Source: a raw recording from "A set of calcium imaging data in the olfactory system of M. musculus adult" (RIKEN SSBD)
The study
In vivo two-photon GCaMP imaging of the adult mouse olfactory system (sensory neuron cell bodies, their axon terminals in glomeruli, and mitral/tufted cells), comparing activity during nasal airflow and during odors at several dilutions.

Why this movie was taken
It is one recording from an odor series, apparently for a supplementary figure (S4A-S4B, from the file name); its exact role is not stated. A living, tracheotomized mouse receives hexylaldehyde 1:100 (dilution inferred) with artificial sniffing, one cycle per 0.6 s (inferred). GCaMP3 (brighter when calcium rises) is in mitral/tufted cells, probably dendrites in glomeruli. Both panels show the same 509 x 509 µm field, 1.99 µm per pixel. Left: fluorescence in gray. Right: dF/F against the mean of 48-53 s; black no change, red +30%, yellow +80%, white +150% or more, blue -25%, cyan -50%. 88 frames, 0.429 s apart, 3-frame running mean, cover 39.9-77.3 s of 81 s. Odor time is not recorded; onset near 55 s is inferred from other sampled trials. No motion or bleaching correction; movement or focus shift can mimic signal. Single sniffs are not resolved; flicker may be aliasing.

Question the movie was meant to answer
Does mitral/tufted cell fluorescence change around the inferred odor period, and if so where, when and in which direction?

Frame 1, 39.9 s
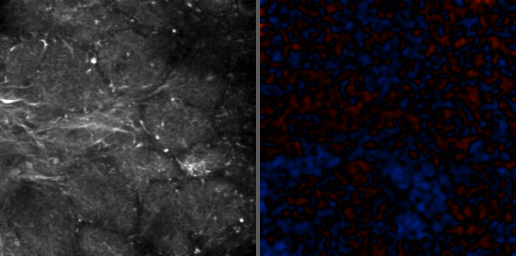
The dendritic tufts of mitral and tufted cells fill the rounded territories of this olfactory bulb, each roughly 100 µm across and probably a single glomerulus. Darker seams between them probably hold vessels and unlabelled juxtaglomerular cells. Brighter strands crossing the middle may be labelled dendrites or superficial fibres; this frame cannot identify them.

From other work, sensory neurons expressing the same odorant receptor converge on a glomerulus and release glutamate onto these tufts. Calcium then enters the dendrites and GCaMP3 brightens, while periglomerular and short-axon cells provide inhibition that can push output below its resting level. Airflow alone can drive some sensory neurons mechanically, so the artificial sniffing may sustain activity without odor. Hexylaldehyde, an aliphatic aldehyde, should test which glomeruli are excited, which are suppressed and which are left alone.

About 15 s before the inferred odor onset, the tufts look near rest: dF/F is mostly a weak mosaic of both signs, with no glomerulus strongly active. Glomerulus-sized patches in the lower centre and a band below the strands sit slightly under the 48-53 s reference. Their calcium may be a little lower now than it will be then, through ongoing or airflow-driven fluctuation, but a small focus shift could look the same.

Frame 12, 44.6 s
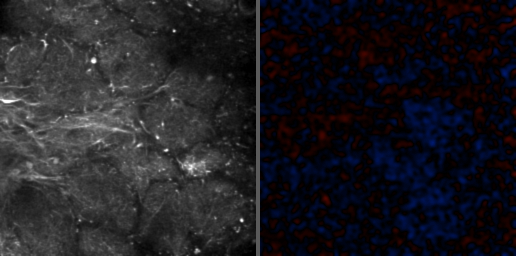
The mitral and tufted tufts remain near rest, and their small calcium fluctuations seem partly shared between glomeruli and partly private to each. From about 40.8 to 42.9 s much of the field sits slightly below the reference, and by 43.8 s it is mostly back to a weak mosaic. A dip spanning so many glomeruli probably reflects a common influence, such as airflow drive or network inhibition, though a slight focus shift or sniff aliasing could produce it too.

At 44.6 s the lowering is more selective: the rounded glomerulus right of the strands and another below it dip, while the strands and several upper territories are level or slightly up. Because the dip roughly follows glomerular outlines, local calcium fluctuation in those tufts becomes more plausible. All these changes are weak and unsteady, so they set the background that any odor response must exceed.

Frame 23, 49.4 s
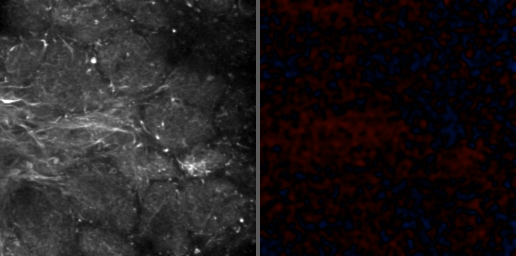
The mitral and tufted tufts are still fluctuating around rest, with no sustained activation about 5 s before the inferred odor onset. The glomerulus-shaped dip at 44.6 s did not stay selective: by 45.5 s it had spread over the strands and many neighbouring territories, then faded by about 47.6 s. That weakens my local-calcium reading and again favours a shared influence, either network or airflow drive or a small focus shift.

One signal was truly local. Small streaks within or along the edge of the small upper-left glomerulus rose from about 45.5 to 46.8 s and were gone by 47.6 s. A single dendritic branch or tuft probably had a brief spontaneous calcium event, though slight movement of the bright process there could mimic it.

At 48.5 s the territories right of the strands are slightly up and the strands slightly down; at 49.4 s this largely reverses. Such weak alternation, inside the reference window itself, suggests background rather than a lasting shift.

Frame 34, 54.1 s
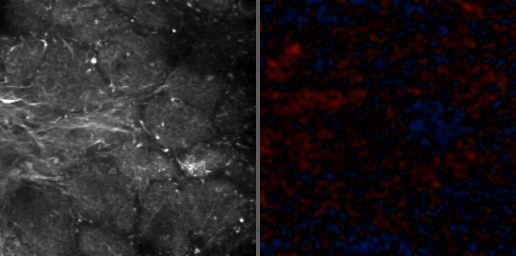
The mitral and tufted tufts are still near rest just before the inferred odor onset, but some glomeruli already follow the artificial sniffs. The strand region is raised at 49.4 s, lowered at 50.2, 51.9 and 53.2 s, and flat or slightly raised at 51.1 and 52.4 s, a return time of about 1.5 s. A 0.6 s sniff sampled every 0.429 s would alias to that period. The rhythm is glomerulus-specific: about 3% of resting fluorescence in the strand territory and the bright tuft, weaker right of the strands and at far lower right, and nearly absent from the upper territories. Labelled landmarks hold position and brightness without it, so airflow-driven calcium is more likely than tissue movement. From other work, nasal airflow drives about half of the sensory axon glomeruli (PMC13116878). The running mean shrinks this rhythm about fivefold.

At 54.1 s the pattern is more patchy. The small upper-left glomerulus brightens again, as it did around 46 s and faintly at 50.2 s, which fits recurring spontaneous or airflow-driven calcium in its tufts. A band along the strands' upper edge also rises, while the glomerulus to their right dips. With odor timing uncertain, an early response cannot be excluded, but only persistence would separate it from this background.

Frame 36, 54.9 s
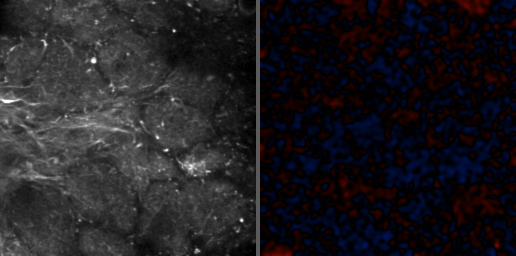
The mitral and tufted tufts still show no glomerulus-wide odor activation as the inferred onset arrives, and the local rises at 54.1 s have not persisted. Calcium in the small upper-left glomerulus and along the strands' upper edge falls back through 54.5 s, so both probably belonged to the ongoing fluctuation. The strands dip again by 54.9 s, about 1.5 s after their last low, which fits airflow-driven activity following the sniffs. The glomerulus to their right has recovered from its dip, while the bright tuft below it is now slightly low.

Two small patches deserve following. One at the top right edge stays raised throughout and strengthens to about +8% by 54.9 s; another, in the lower-left corner, newly appears at about +6%. The corner patch is the better candidate for the first calcium entry into odor-driven tufts: in a second hexylaldehyde trial the same corner is already near +25% at this moment. The running mean makes neighbouring frames overlap, so either patch may borrow signal from the next frame.

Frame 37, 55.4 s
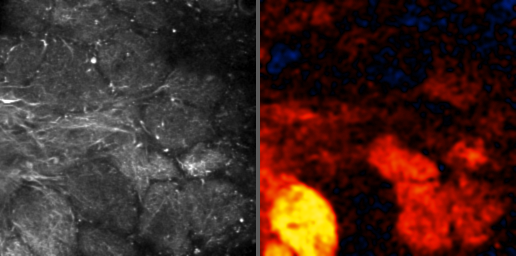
The tufts of several glomeruli have switched on together, very probably the hexylaldehyde response, since calcium rises within one frame step close to the inferred onset. The large lower-left glomerulus is strongest, near +80% across its whole territory, and the corner patch beside it reaches about +60%. A cluster at lower right rises by about 15-35%, most in the elongated tuft beneath the strands and least, about +13%, in the bright tuft. The glomerulus between these groups stays near rest. Such sharp, outline-filling borders, visible in the raw fluorescence too, argue against movement and fit receptor-specific glutamate input; the unequal sizes probably reflect different odor sensitivity. The running mean dilutes the rise to roughly a third of its real step.

The strands rise weakly, perhaps through active dendrites or out-of-focus light. The small upper-left glomerulus dips by about 5%, which is within background flicker, so lateral inhibition there remains a guess. The corner patch at 54.9 s was plausibly the response's first sign; the top-right patch was not, because it has now weakened instead of growing.

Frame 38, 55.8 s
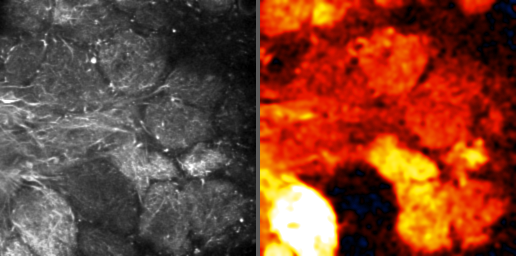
The hexylaldehyde response now spans most glomeruli of the field, with the upper ones appearing one frame step after the lower ones. The large round upper glomerulus, flat at 55.4 s, lights across its outline to about +40%; the one right of the strands is at about +35%, and a patch at the top edge at about +70%. The lower-right cluster roughly doubles, from +35% in its far member to +80% in the elongated tuft. In the large lower-left glomerulus calcium reaches or passes +150%, the top of the scale.

This order is not good evidence for separate recruitment waves. The delay is at most about 0.4 s and grades from the bottom of the field to the top, as it would if a near-simultaneous onset fell midway through the line scan. Real differences are probably smaller: from other work, odor onset latencies of juxtaglomerular cells span only about 150 ms across glomeruli (PMC6397951).

The glomerulus between the two early groups stays near reference, arguing against a field-wide focus shift. Its tufts are either undriven or held down by inhibition. The small upper-left glomerulus is only slightly above reference, so its dip gives little support for lateral inhibition.

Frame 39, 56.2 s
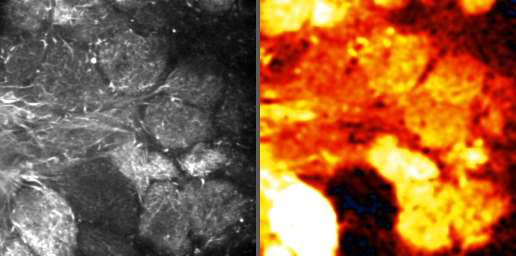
The hexylaldehyde response has spread to nearly the whole field, and the round upper glomerulus and the one right of the strands now read about +60%. Allowing for the running mean, their tufts did not climb gradually: calcium rose in one abrupt step, and the round glomerulus seems to fall back from it already. A strong first burst of receptor-driven glutamate would give such a step. The lower-right cluster reaches about +60-80% and the elongated tuft above +100%, with two top-edge patches near that level and a smaller glomerulus near the right edge now clearly active. The lower-left glomerulus is off scale; its fluorescence suggests about +230%.

The small upper-left glomerulus is the clearest true latecomer, only near +10% while neighbours at the same level of the field exceed +40%. It may receive weaker drive or start out inhibited.

Selectivity persists: the glomerulus between the early groups stays near reference, and the narrow seam beside the round upper glomerulus lags, so scattered light alone cannot explain the broad increase.

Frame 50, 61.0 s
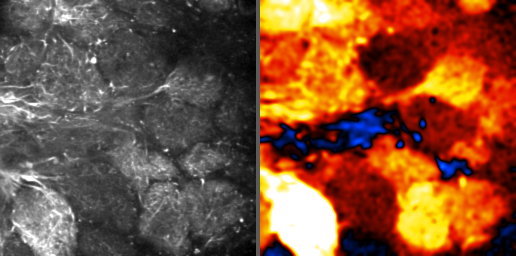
The hexylaldehyde response peaks broadly near 57 s, then splits into sustained, transient and suppressed territories. Calcium in the large round upper glomerulus falls from about +60-75% to near +10%, and the one right of the strands follows more slowly to about +15%. The bright tuft drops from about +60% to zero, and the corner patch from above +100% to below reference by 58.8 s. Receptor adaptation, local inhibition or fading drive could explain these transients. The wedge-shaped glomerulus, its attached process and the lower-right pair stay high, and fluorescence puts the lower-left glomerulus still above +200%. The small upper-left glomerulus rises late to about +45%.

The strand territory first rises to about +25%, then crosses below reference between 58 and 59 s and reaches about -10%, locally -20%. This is probably suppression of its airflow-driven resting activity: the same fibres stay recognisable but dimmer, labelled landmarks keep their sharpness and brightness, and a second trial dims the same strands at the same time. A focus shift would not do that. The sharp new processes belong to activated glomeruli. From other work, suppressed mitral/tufted responses usually accompany reduced glutamate input (PMC8059884), so weaker sensory drive is as plausible as local inhibition.

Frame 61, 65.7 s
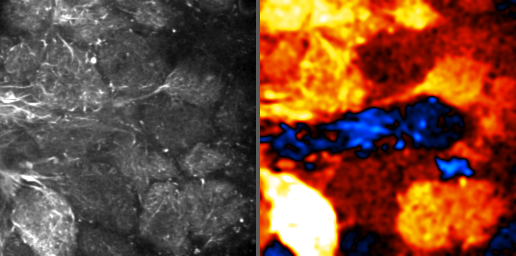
The hexylaldehyde response now decays at different rates in different glomeruli, while suppression deepens. Calcium in the glomerulus right of the strands falls smoothly from about +15% to zero near 64-65 s and then a few percent below across its outline. The elongated tuft drops from about +65% to +15%. The wedge-shaped glomerulus holds until about 63 s before declining, the left member of the lower-right pair fades slowly while the right one holds, and the lower-left glomerulus stays off scale, easing in fluorescence toward +200%.

The strand territory sinks further, from about -10% to -18%, and its 1.5 s sniff rhythm is down to about a third of its pre-odor size while strongly driven glomeruli show that rhythm more clearly. Loss of airflow-driven activity explains both changes, and landmarks stay in focus. The undershoot right of the strands could likewise be inhibition outlasting excitation or reduced sensory drive.

A small top-edge glomerulus instead climbs from about +35% to +80%, fastest between 61 and 63 s. The rise follows the same course in a second trial, so it is a reproducible response, through delayed drive or release from inhibition.

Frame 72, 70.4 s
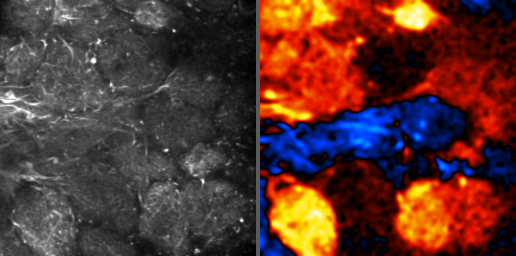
The hexylaldehyde response enters a fast, largely shared fall that probably marks the end of the odor. Calcium in the lower-left glomerulus finally leaves the top of the scale; its fluorescence suggests a drop from near +195% to about +85% between 66.5 and 68.2 s. The wedge-shaped glomerulus falls through the same steps toward +20%, the lower-left fan of processes follows, and the upper-left territories fade just after. The same fall comes at the same time in a second trial, as expected for a timed stimulus, although odor offset is unrecorded. It comes about 12 s after the response began.

The decay is not uniform. The lower-right pair brightens briefly around 68 s before its right member falls, which resembles a small off-response. The late-rising top-edge glomerulus climbs to about +100%. Release from inhibition at odor end could explain both.

The glomerulus right of the strands bottoms at about -13% from 67.4 to 69.1 s and has begun to recover, near -8% by 70.4 s. The strand territory instead keeps sinking, to about -24%. Landmarks remain sharp, so these are probably true calcium changes; suppression there outlasts the excitation.

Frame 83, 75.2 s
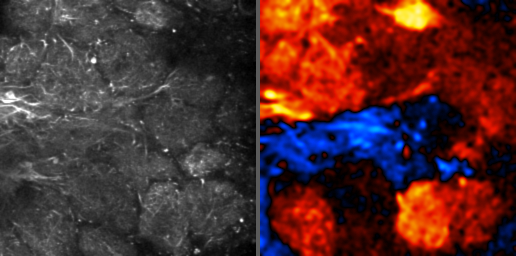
The tufts of the lower-left glomerulus are now losing most of their remaining odor-evoked calcium, falling smoothly across their outline from about +85% to +25%. From other work, GCaMP3 signals can decay in about 0.2 s in heart cells (PMC4630588), so this roughly five-second fall probably tracks fading input, firing or slow calcium clearance rather than the sensor alone. The lower-right pair declines only by about 10%, and the late top-edge glomerulus eases to just below +90%, so each glomerulus still follows its own clock.

The glomerulus right of the strands recovers, from about -8% to near zero, mostly by 74 s. The round upper glomerulus drifts from near zero to about +10%. Both changes suggest that inhibition is lifting or airflow-driven activity is returning.

The strand territory does not recover: it stays near -25%, and its 1.5 s sniff rhythm is now almost gone, although neighbouring glomeruli still show it. Its tufts probably no longer follow airflow, through lasting inhibition or loss of sensory drive. Directly beside it the raised processes fade little, which marks two differently driven sets of dendrites.

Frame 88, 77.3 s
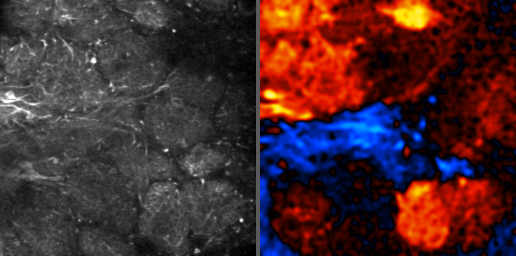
The hexylaldehyde response is nearly over in the lower-left glomerulus, the strongest responder, where calcium in the tufts falls smoothly from about +25% to +10%. The wedge-shaped glomerulus and its attached process fade too, the wedge to near reference, so sensory drive to both has probably largely gone.

The glomerulus right of the strands hovers around zero, its upper part dipping slightly near 76.4-76.9 s before recovering. Its suppression has mostly lifted, leaving background-sized fluctuation. The round upper glomerulus slips back toward reference, so its small rise at 75.2 s is weak evidence for returning activity.

The lower-right pair, the late top-edge glomerulus and the upper-left territories decline only slightly, suggesting lingering excitation. The strand territory stays near -26%, about 10 s after the shared fall, so its suppression outlasts most of the excitation. It is reversible: a second trial starts with these strands at the same brightness as this one did and ends with the same deficit. Overall, excitation and suppression near the inferred odor period are both clear and glomerulus-specific; what causes the suppression is not shown.

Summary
In the olfactory bulb, sensory axons carrying one receptor type excite mitral and tufted dendrites within a glomerulus, while local interneurons restrain and reshape that output. GCaMP3 reports the resulting calcium. From 39.9 to 54.9 s the tufts fluctuated weakly around rest; the strand territory and a few glomeruli carried a 1.5 s rhythm, best explained as aliased, airflow-driven sniff activity. At 55.4-55.8 s most glomeruli switched on within about one frame, the large lower-left one most strongly, and activity peaked broadly near 57 s. The round upper glomerulus and the bright tuft then fell back within seconds, whereas the lower-left one stayed off scale until a sharp, shared fall at about 66.5-68 s, probably odor end, and was near +10% by 77.3 s. The glomerulus right of the strands rose, sank to about -13% near 68 s and recovered. A top-edge glomerulus rose late. The strand territory rose briefly, then sank steadily to about -26% and lost its sniff rhythm.

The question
The movie answers yes, in both directions, but not for exact timing relative to odor. Mitral/tufted fluorescence increases strongly in many glomeruli, starting between about 54.9 and 55.8 s. Comparing 54.1 with 55.8 s shows outline-filling rises in raw fluorescence and dF/F, while one glomerulus between the strongest responders stays near reference. The order between lower and upper glomeruli may only reflect line scanning. Decay differs by glomerulus between 58 and 77.3 s. Suppression is clearest in the strand territory, below reference from 58-59 s to the end, and briefer right of the strands. Landmarks stay sharp, and a second hexylaldehyde trial starts from the same image and repeats both suppressions, so a focus shift is unlikely. Without recorded odor timing or a no-odor control, attribution to hexylaldehyde remains very likely but inferred.

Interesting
The top-edge glomerulus climbed from about +35% to +80% between 61 and 65.7 s, reached about +100% near 70 s and stayed high as others decayed. The second trial shows the same rise, so I am sure of it but not of its cause: slow receptor drive or release from inhibition. Imaging its sensory terminals alongside its tufts, with and without blocking GABA receptors, would separate these.

The strand territory followed the sniffs before the odor and stopped afterward, with its fluorescence down by a quarter. This suggests the odor silenced airflow-driven activity for at least 10 s beyond the main response. Other work finds suppressed mitral/tufted calcium usually matched by reduced glutamate input (PMC8059884), so the silencing may begin in the sensory neurons. Terminal imaging and a no-odor airflow trial would test it.

The glomerulus between the early responders stayed near reference through 56.2 s despite intense neighbours, then rose by only about 15%. It may lack a sensitive receptor or be inhibited; its early silence is clear, the mechanism is not. Higher concentrations, other aldehydes and terminal imaging would tell which.

